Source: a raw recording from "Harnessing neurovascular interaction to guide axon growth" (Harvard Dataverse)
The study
The authors grow microvessels from human brain endothelial cells (hCMEC/D3, unlabelled) and GFP-labelled human brain pericytes in a collagen/hyaluronan hydrogel, for use in spinal cord repair research. This assay tests their barrier; no neurons or axons are described in it.

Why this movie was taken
It is one of many fields, several per device, recorded with or without thrombin to compare dye entry. This file's name says static (read as grown without flow) and names no thrombin; day 5 of culture per the paper. 4-kDa FITC-dextran is perfused through the gel, outside the vessels. Grey is 488 nm fluorescence, one channel shared by GFP (bright cells) and dextran (diffuse); cells or lumens that exclude dye look dark. Single confocal plane, 0.82 µm/pixel, 72 frames at 60 s steps: frames 1-60 are 0-59.0 min, frames 61-72 are 65.4-76.4 min, joined across a pause. Time 0 is frame 1; perfusion onset and pump rate are unrecorded. Smoothed, fixed contrast, gamma 0.7, not registered, so gel or focus drift can move cells or take them out of plane. Abrupt view changes or horizontal seams are artefacts. The field need not contain a lumen.

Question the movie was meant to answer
How does dextran fluorescence change over time in the gel and inside any microvessel lumens, without thrombin?

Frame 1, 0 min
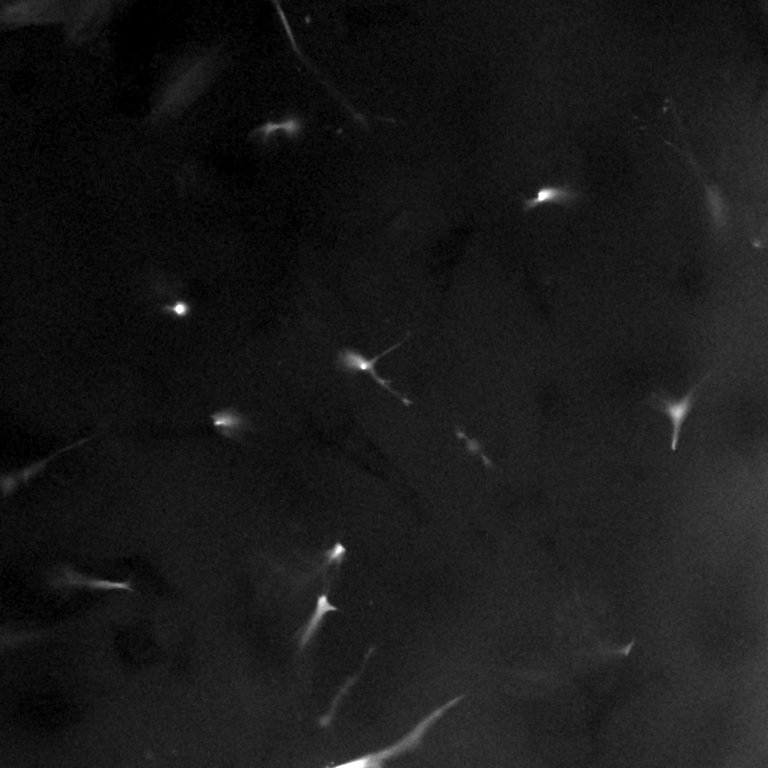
Human brain pericytes and endothelial cells share a collagen/hyaluronan gel here, and the assay asks whether the endothelial cells have sealed any tubes they formed. In brain capillaries, endothelial tight junctions restrict passage between cells, and pericytes in the wall support that barrier. The 4-kDa dextran, only a few nanometres across, should pass easily through the gel's pores. Because it arrives from outside, a sealed lumen should stay dark as the matrix brightens, whereas a leaky one should fill. Without thrombin, which in other endothelia contracts cells and opens junctions, this field should report resting permeability.

At this first time point the matrix holds little dextran: the gel between cells is dim, with a slightly stronger haze along one side that may mark where tracer is entering, though out-of-focus GFP could add to it. The pericytes are sparse and mostly separate. Many are spindle-shaped or extend thin, branched processes, as cells gripping a fibrous matrix do; a few are compact and rounded, or simply cut end-on by the focal plane. No pericyte clearly ensheathes a tube. Faint dark patches and a dark oblique band near the central pericytes could be unlabelled endothelial cells or lumens, but with so little dextran around them, exclusion cannot yet be judged.

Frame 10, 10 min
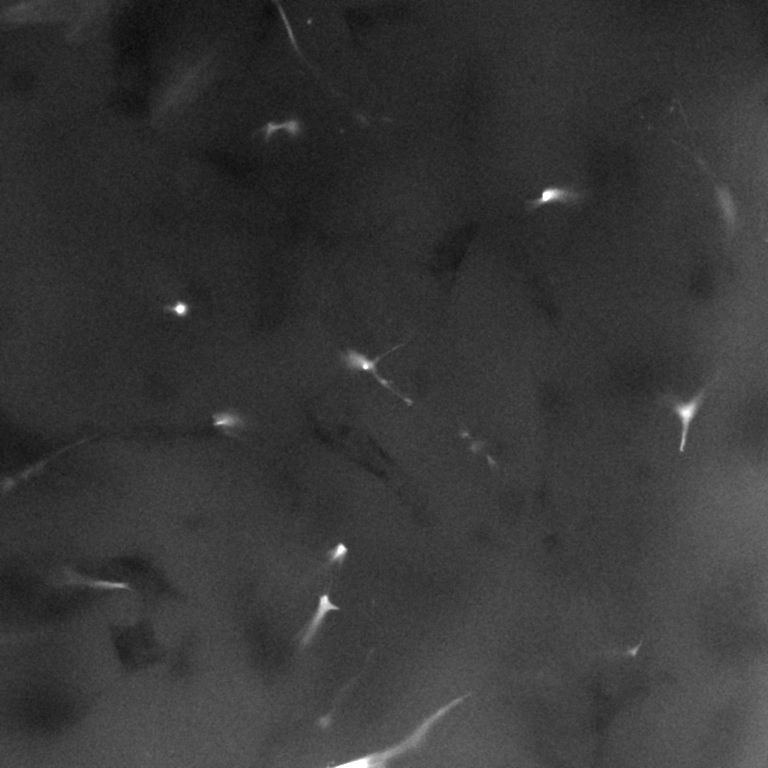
Dextran is now spreading through the matrix, and the unlabelled cells or lumens that exclude it are becoming visible. Loading starts slowly and roughly doubles in rate after the first four minutes, as if a tracer front has just arrived. The gel gains most along the edge where a long bright pericyte crosses the border; the side that was hazy at the start is still bright but gains no more than the side opposite, so its haze does not mark the entry route. A molecule this small could diffuse a few hundred micrometres in ten minutes, so diffusion may suffice, though perfusion could contribute.

Several patches lag behind the gel: the oblique band beside the central branched pericyte, a tapered patch above it, and angular areas around the spindle-shaped pericyte near the opposite edge. These are probably endothelial cell bodies, sealed lumens or both; exclusion alone cannot separate them. The oblique band has darker margins around a greyer middle, which could be endothelial walls around a partly filled space, or simply adjacent cells.

The pericytes keep their shapes, but those near the hazy side are carried outward together by about 4-7 µm while those on the opposite side move less than 1 µm. That graded shift suggests the gel is stretching rather than the cells migrating. Some faint processes dim, probably from focus drift.

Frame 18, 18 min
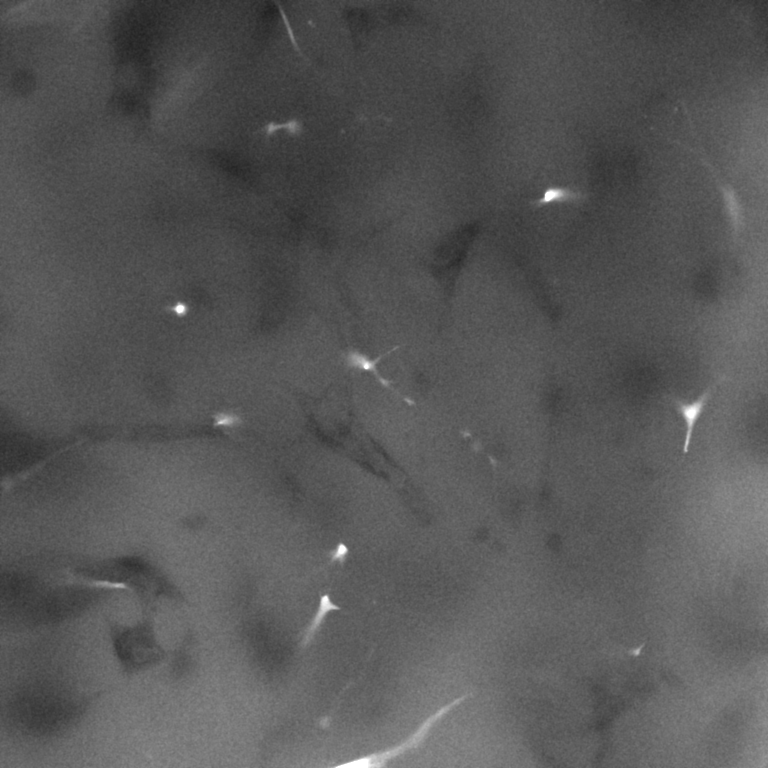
The matrix loads with dextran at its fastest in this interval, steadily rather than in a burst. Gel around the spindle-shaped pericyte has brightened strongly, and the edge near the long bright pericyte still gains as much as anywhere, while the side that was hazy at first now gains least. The unlabelled cells lag behind, so their outlines sharpen. Thin dark strands now link the angular patch to the patch beside that spindle-shaped pericyte, and a fine tail trails from the tapered patch. These branched shapes suggest endothelial cells extending processes or joining into cords.

The angular and tapered patches and the oblique band show greyer interiors within darker margins. Dextran in a lumen could explain this, but so could gel between cell processes or fluorescence from other depths, so leak is not established.

A long dark band ends at a compact pericyte, possibly an endothelial cord with a pericyte attached, though wrapping is not visible. Pericyte bodies hold their shapes; some faint processes lose contrast, probably against brighter gel or through focus drift, so retraction is unproven.

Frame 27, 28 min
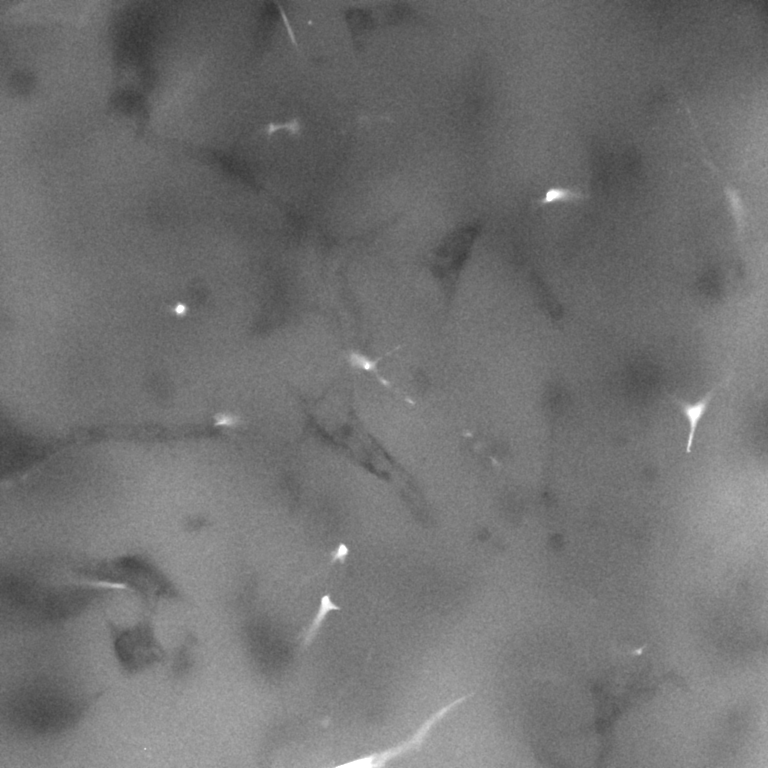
Dextran keeps accumulating in the matrix without levelling off, nearly as fast as before. The brightening is now almost even across the field, and gel on the side that started darkest has overtaken part of the side that was hazy at first, so the tracer is not simply spreading from that hazy side. The darker outlines now trace a network: patches at one corner link through a tapering strand to a branch point, and from there a pair of thin dark lines runs toward the central branched pericyte. These are probably endothelial cells joined into cords, revealed by the tracer rather than newly grown.

Parts of the long band ending at the compact pericyte show a slightly greyer core between darker edges, like the oblique band, but the band as a whole stays at about four-fifths of the gel's brightness. A narrow tube holding some dextran would fit, but light from gel above and below a thin cord would look similar. The angular and tapered patches brighten in step with the gel and remain roughly half as bright at their darkest, so they still exclude tracer, as intact cells would; no abrupt filling marks a breach.

A faint pericyte process lies along the long band's wider end, suggesting contact. Pericyte bodies barely change shape; the small outward shift on one side, with the other side still, continues the earlier gel stretch.

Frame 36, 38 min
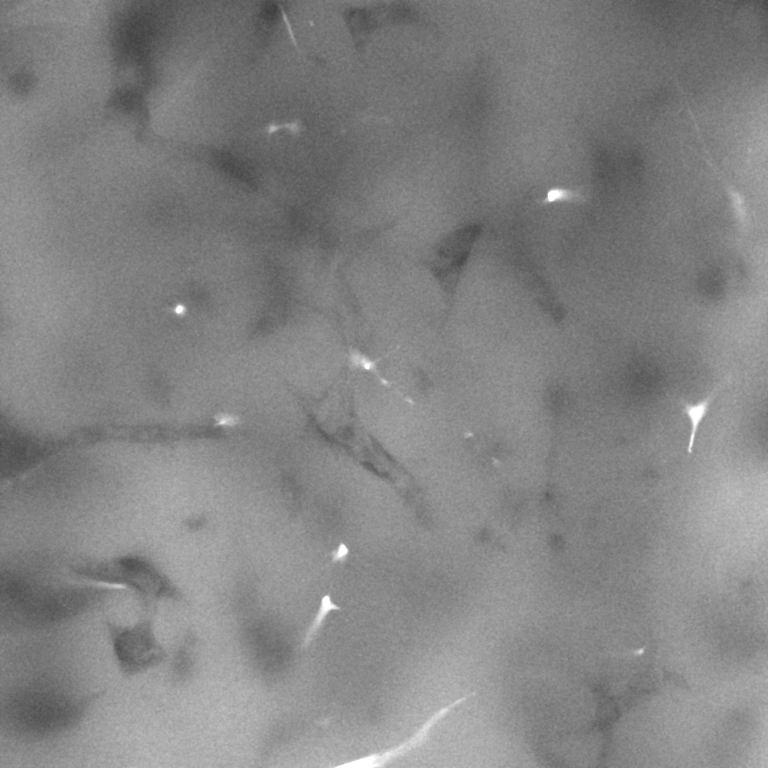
Dextran goes on loading the matrix, more slowly now but without a plateau. Gel along the edge near the long band's wider end has brightened most clearly, while gel on the far side of the tapered patch still lags. Unseen cells above or below the plane may partly cause that unevenness by displacing tracer-filled gel.

The oblique band looks like a lattice: thin dark strands enclose paler spaces. Those spaces hold about three-quarters to four-fifths of the gel's brightness and rise in step with it, so they are not catching up. That fits branching processes with some matrix between them at least as well as a tube that fills. The long band and the tapered patch also keep the same fraction of the gel's brightness as ten minutes ago, so both still exclude tracer, at least partly. The long band's slightly greyer core brightens only in step with the gel and remains ambiguous.

Pericyte bodies hold their shapes and move by no more than about 1.5 µm, on the stretching side only. The process at the long band's wider end stays faint, so contact there is no better established.

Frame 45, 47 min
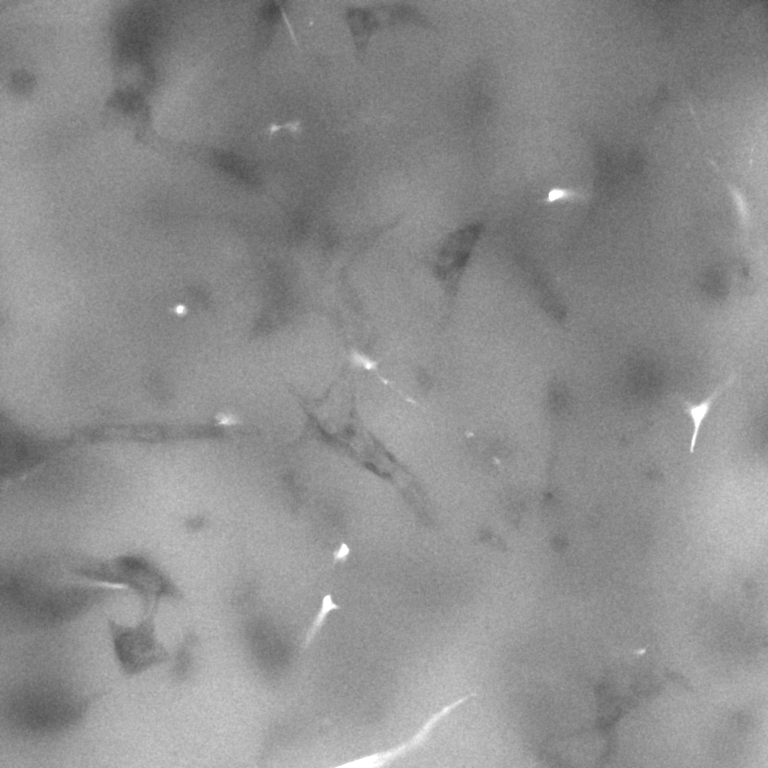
Dextran is still entering the matrix, but this interval adds only a modest, fairly even brightening of about a tenth, as expected if the gradient between source and gel is shrinking. A true plateau cannot be claimed yet.

The endothelial structures stay darker than the gel, and none fills abruptly. Toward its wider end the long band shows two thin dark margins around a slightly greyer core, and it continues as a faint strand past the compact pericyte. Margins like these could be the endothelial walls of a narrow tube, but the band stays near four-fifths of the gel's brightness, as it has since about 17 min, and elsewhere along it the core is as dark as the margins. Tracer inside or light from above and below both remain possible. The oblique band shows pointed processes near the central pericyte, resembling the protrusions endothelial cells use to explore matrix. They were faintly present before, so growth is not shown.

One side process of the central pericyte fades while an arm of the branched pericyte near the far edge becomes clearer. Such opposite changes, with cell bodies almost unmoved, suggest a slight focal shift rather than retraction or outgrowth.

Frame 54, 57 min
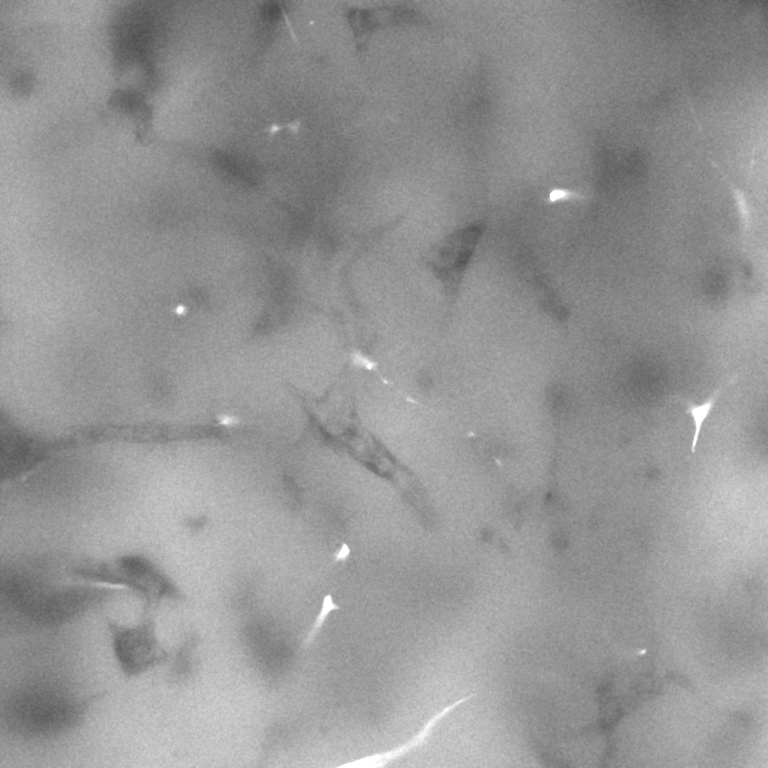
Dextran loading has slowed further: the gel gains only about seven per cent over these nine minutes, most noticeably toward the side of the long band's wider end, and the bright-to-dim unevenness persists. The matrix is probably approaching balance with its source, but it is still climbing.

The endothelial structures still exclude tracer. The tapered patch and the angular patches stay darker than the gel after nearly an hour, longer than a small dextran should need to cross the matrix around them, so slow delivery alone is an unlikely explanation. Intact membranes of solid cell bodies would do this as well as sealed junctions around a lumen.

The long band keeps the same profile, at about four-fifths of the gel's brightness, so it is not filling. The paired lines running to the central pericyte can be followed as a curved, narrow strand, perhaps a slender cord. The tapered patch has a paler flank, at about 70 per cent of the gel against 60 per cent for its other side; a sloping cell edge passing through the focal plane, or a compartment letting in some tracer, could give this. With pericytes almost unmoved, a small focal change explains such differences better than remodelling, and no lumen visibly fills.

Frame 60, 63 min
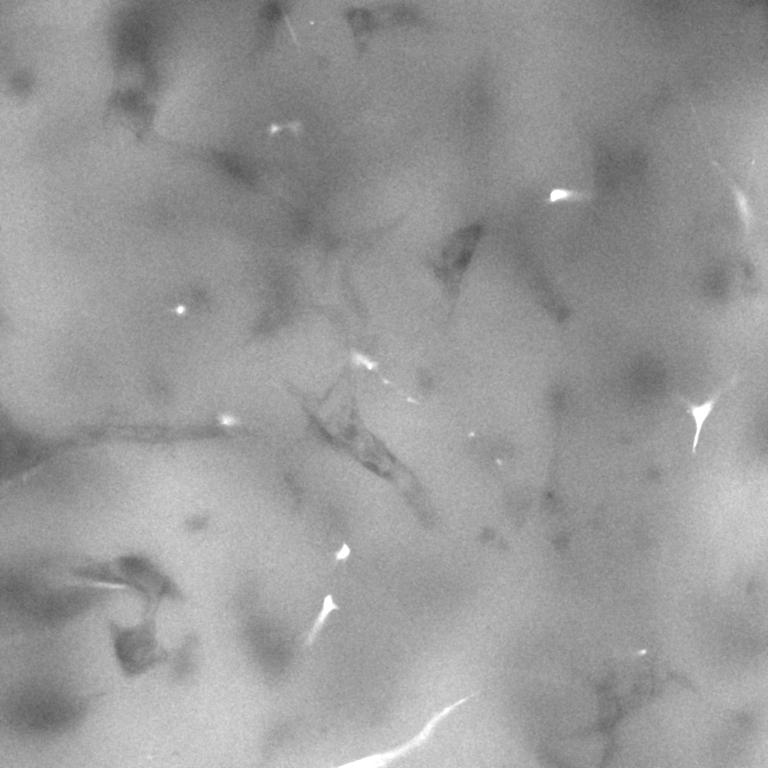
The matrix is still gaining dextran, slowly: the gel brightens by about 3-4 per cent over these six minutes, a little more slowly than before, up to 59 min, the last frame before the recording pause. The gradient into this plane has shrunk but not vanished, so balance with the source has not been reached. Uneven brightness persists, so cells above and below the plane probably contribute to it as well as slow delivery.

The endothelial structures still exclude tracer, with no sudden filling. The tapered and angular patches keep their contrast, and the strand joining the two angular patches is somewhat clearer. The oblique band's fine processes point toward the central pericyte and seem to reach it, suggesting endothelial-pericyte contact, though a single plane cannot confirm touch. The long band holds at about four-fifths of the gel's brightness, core and margins alike, so it is neither fading nor filling; a thin cord with light from above and below, or a tube that took up tracer early, would both stay like this.

Pericyte bodies stay put while different fine processes sharpen or fade, so a small focal change explains these differences better than growth or retraction.

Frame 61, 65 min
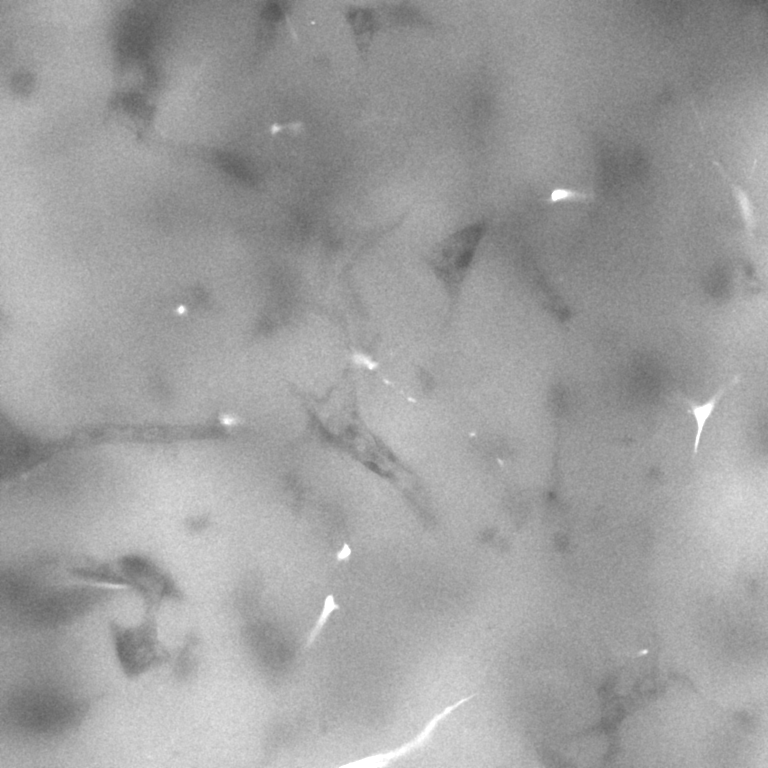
The matrix steps up in dextran signal across the recording pause: over the 6.4 minutes from 59 to 65.4 min the gel brightens by about six per cent everywhere, most toward the side of the long band's wider end. That is more than the slow climb just before the pause would add. Tracer kept entering while nobody was recording, and the restart may also have altered delivery or illumination, so the extra step should not be read as a burst of tracer entry.

The step makes a useful test of the endothelial structures, and none fills. The tapered and angular patches and the long band brighten only in proportion to the gel, each keeping almost the same fraction of its brightness as before the pause, as intact cells or sealed lumens seen with some out-of-focus light would. For the long band, at about four-fifths of the gel, this still cannot separate a partly leaky tube from a thin cord.

The strand joining the angular patches and the oblique band's fine processes look much as they did at 59 min, and pericyte bodies move by about a micrometre. The apparent contact with the central pericyte therefore persists within this plane but remains unconfirmed.

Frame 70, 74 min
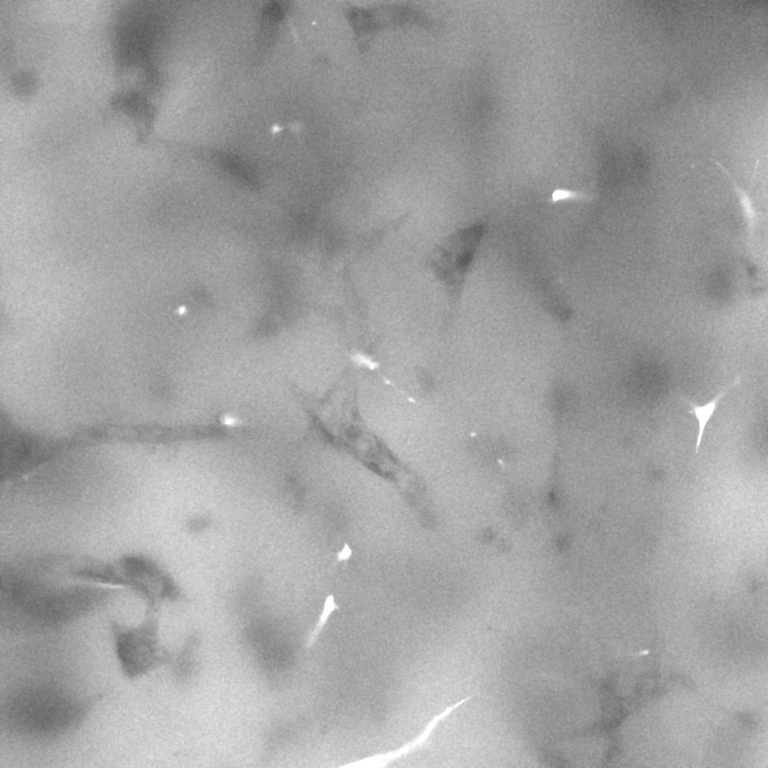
The matrix now sits at an apparent dextran plateau: the gel brightens by only one to two per cent over nine minutes, about a quarter of the rate before the pause. Tracer entering and leaving this plane could be close to balanced, but the slowing coincides with the restart, so altered perfusion could equally have ended the climb. Against that steady level the tapered and angular patches still exclude tracer, and nothing fills suddenly or progressively. For a molecule this small, that means intact membranes or sealed junctions persist without thrombin. It does not yield a wall permeability, because no lumen is clearly identified.

The long band keeps its profile at about four-fifths of the gel, and the oblique band's processes near the central pericyte keep their contrast. The strand joining the angular patches shows a little more clearly. With pericyte bodies unmoved apart from a slight drift, a small focal shift explains this better than sprouting or retraction.

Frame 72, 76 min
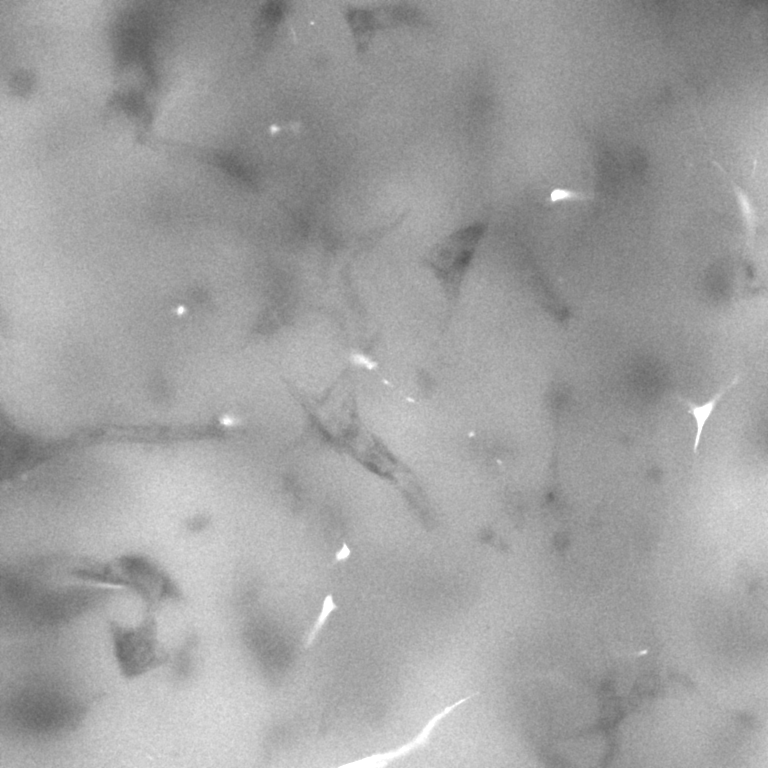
The matrix holds its dextran plateau through the last two minutes, with no brightening beyond frame-to-frame noise, and no endothelial structure fills. The tapered and angular patches remain darker than the gel, so their membranes or junctions still keep tracer out at the end of the recording.

The two angular patches and the strand joining them partly border a rounded space that is as bright as the gel. That space could be matrix between joined cells or an unsealed lumen cut across; a single plane cannot tell. A thin pericyte process lies beside one of these patches, a possible contact rather than demonstrated wrapping.

The pericytes and dark structures shift slightly together, so the gel is drifting rather than the cells migrating. Without thrombin, then, this field shows gradual matrix loading to a near-plateau and persistent exclusion by some structures. Because no lumen is confirmed, it supports intact cells but does not measure vessel barrier function.

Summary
Pericytes and presumed endothelial cells share a porous gel that 4-kDa dextran can penetrate, while intact membranes and sealed junctions should exclude it. At 0 min the matrix held little tracer. It loaded fastest from about 5 to 26 min, reached half its final brightness by about 23 min, slowed through 44 min, and was still climbing at 59 min, just before the recording pause. It stepped up about 6% across the pause and then stayed nearly flat from 65 to 76 min. The early haze on one side was not the entry route: the first gain was largest along the edge crossed by a long bright pericyte, and later gain favoured the side opposite the haze.

Loading revealed unlabelled cells by exclusion. The darkest parts of the tapered and angular patches stayed near half the gel's brightness to the end. The oblique band looked like a lattice of thin processes around paler spaces. The long band held about four-fifths of the gel's brightness from about 17 min onward, consistent with a thin cord lit from above and below or with a narrow tube that took up tracer early. Nothing filled abruptly. Pericyte bodies largely kept their shapes; fading processes are better explained by focal change or lost contrast than by retraction.

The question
The movie answers this partly. For the gel, without thrombin, dextran fluorescence rises steeply to about 26 min, slows by 44 min, still gains until 59 min and changes little from 65 to 76 min. That final plateau begins at the restart, and another field of the same n2 culture (field 03) steps up and stops rising there too, so it may reflect changed perfusion or imaging rather than natural balance. For lumens, there is no firm answer, because none is confirmed in this single plane. The tapered and angular patches exclude tracer throughout, but solid cells would do the same. The long band is the best tube candidate; its core brightens only in proportion to the gel, so it shows no progressive leak, though early filling cannot be excluded. Tightness cannot be assumed either: hCMEC/D3 monolayers form only moderately restrictive barriers, with low claudin-5 (PMC7449095). The field measures no wall permeability and cannot show thrombin's effect.

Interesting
1. The gel stretches rather than merely drifts. A pericyte near one side moves outward about 20 µm by 59 min, some 70% of it before 26 min, while one opposite moves less than 1 µm: a strain of roughly 5% across the field. In field 03 of the same culture the opposite side moves outward instead. Perfusion pressure or swelling could stretch the matrix. Confidence in stretch is fairly high, in its cause low; bead tracking with pressure recording, with and without perfusion, would test it.

2. Two angular cells and their connecting strand border a rounded space at about 96% of gel brightness, visible from about 17 min and clear at 65 and 76 min. It could be an open early lumen, matrix cleared by proteolysis, or ordinary gel between processes. Confidence in a lumen is low. Z-stacks with VE-cadherin, podocalyxin and collagen imaging would distinguish these.

3. A compact pericyte sits on the long band, and another's process lies beside an angular cell, as if pericytes are contacting endothelial cells. Confidence in closeness within the plane is moderate, in true contact low. Labelled endothelium, laminin or collagen IV staining and 3D imaging would test for attachment and shared basement membrane; comparing distances with randomised positions would test for recruitment.

